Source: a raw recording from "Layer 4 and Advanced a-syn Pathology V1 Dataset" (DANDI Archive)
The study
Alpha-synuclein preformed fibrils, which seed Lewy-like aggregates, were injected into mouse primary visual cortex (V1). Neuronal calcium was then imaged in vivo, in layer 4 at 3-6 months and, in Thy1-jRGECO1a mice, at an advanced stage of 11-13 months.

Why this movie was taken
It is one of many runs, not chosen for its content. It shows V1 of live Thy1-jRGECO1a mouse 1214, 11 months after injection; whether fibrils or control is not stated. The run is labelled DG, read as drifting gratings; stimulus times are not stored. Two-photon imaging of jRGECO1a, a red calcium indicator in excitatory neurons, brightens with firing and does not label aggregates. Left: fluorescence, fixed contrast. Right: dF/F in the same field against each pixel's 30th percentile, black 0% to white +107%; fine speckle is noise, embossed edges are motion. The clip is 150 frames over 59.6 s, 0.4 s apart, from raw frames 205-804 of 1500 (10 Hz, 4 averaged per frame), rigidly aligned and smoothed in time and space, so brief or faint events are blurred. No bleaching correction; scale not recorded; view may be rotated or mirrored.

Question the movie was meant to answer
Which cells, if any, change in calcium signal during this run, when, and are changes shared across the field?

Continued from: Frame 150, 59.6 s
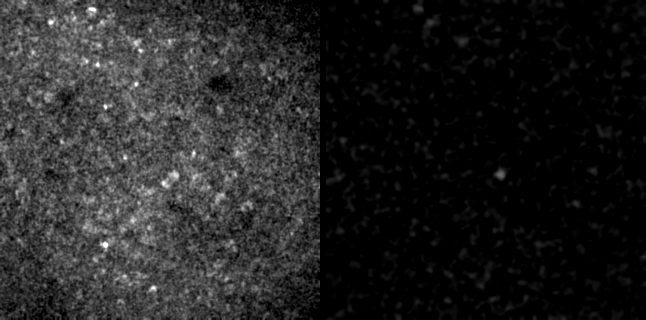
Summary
Excitatory V1 neurons report their own spiking here: firing lets calcium in, jRGECO1a brightens, and the signal fades as calcium is cleared. In these mice the sensor can halve in under 0.2 s (PMC6181368), so signals lasting a second or more mean continued or tapering spiking. Activity comes as shared but selective episodes, in which scattered somata brighten within one to a few seconds while many neighbours stay near baseline. A loose group is already raised at 0.0 s, and a different band peaks at 4.4 s. Further episodes run from 6.8 to 8.4 s, 18.4 to 22.4 s, 30.4 to 34.4 s, 38.4 to 39.6 s, 41.2 to 46.8 s (with the largest volley, widest at 44.8 s), 49.2 s and 54.8 to 58.0 s. Single neurons fire almost alone around 9.6, 17.2 and 59.2 s. Lulls separate many episodes, most clearly from 10.8 to 16.0 s, 26.4 to 30.0 s and 50.4 to 54.4 s. Membership changes, but two overlapping ensembles keep returning. Beneath them, the tissue between somata brightens at intervals close to 4 s.

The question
Largely answered. Many somata clearly change, the strongest far above surrounding tissue, including the two edge neighbours at 32.0 s and the border and edge cells at 45.6 s. Frames at 16.0 and 59.6 s show the near-silent state for comparison. Timing is clear to roughly 0.4 to 0.8 s, limited by smoothing. Somatic changes are shared by scattered subsets, not by every neuron. The background rise and fall is shared by the whole field. It is probably neuropil: it scales with local fluorescence, is weak in vessels, and leaves the contrast of small constant spots unchanged, which argues against light leak and depth shifts. Baseline does not drift down, so bleaching is negligible. Without stimulus times or treatment, the movie cannot show which stimulus drives each episode or whether synuclein pathology alters them.

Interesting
1. The background follows a 4.0 s rhythm, with peaks near 4.0, 7.6, 12.0, 16.4, 20.0, 28.0, 32.0, 40.0, 44.4 and 56.0 s. Averaged over cycles it swings by about 7%, compared with about 1% in this mouse's spontaneous run. Another grating run from this mouse and runs from two other mice show the same 4 s rhythm, a fourth mouse only weakly. Regularly timed gratings are the probable cause; in mouse V1 they drive neuropil more reliably than nearby somata (PMC5519560). Background and somatic activity also repeat at 12 s, perhaps three stimuli. Confidence in the rhythm is high, in its cause moderate. Test by aligning all 1500 frames with stimulus, pupil and running records.

2. Two ensembles recur. One fires at 4.4, 20.8, 28.8 (weakly), about 42 to 43.6 and 56 s; the other at 7.6, 22.4, 44.8 and 57.2 s, and partly at 33 s. Most matches exceed what shuffled timing produces. The second follows the first within a few seconds each time, but not at one fixed point of the 4 s cycle, so tuning to repeated gratings, arousal or recurrent circuitry remain possible. Recurrence is fairly certain, its meaning is not. Test with tuning over repeated gratings and the order of activation in the spontaneous run.

3. Close neighbours diverge, as in the mid-field pair, which exchanges activity at 41.6 to 42.8 s and differs again at 46.8 and 59.6 s. Mouse V1 mixes cells of different tuning, with only weak local clustering (PMC4974656), which could explain this, as could unequal excitability or sensor expression. Divergence is fairly certain. Test with single-cell tuning and targeted electrophysiology, then post-hoc phospho-synuclein staining matched to the same cells.

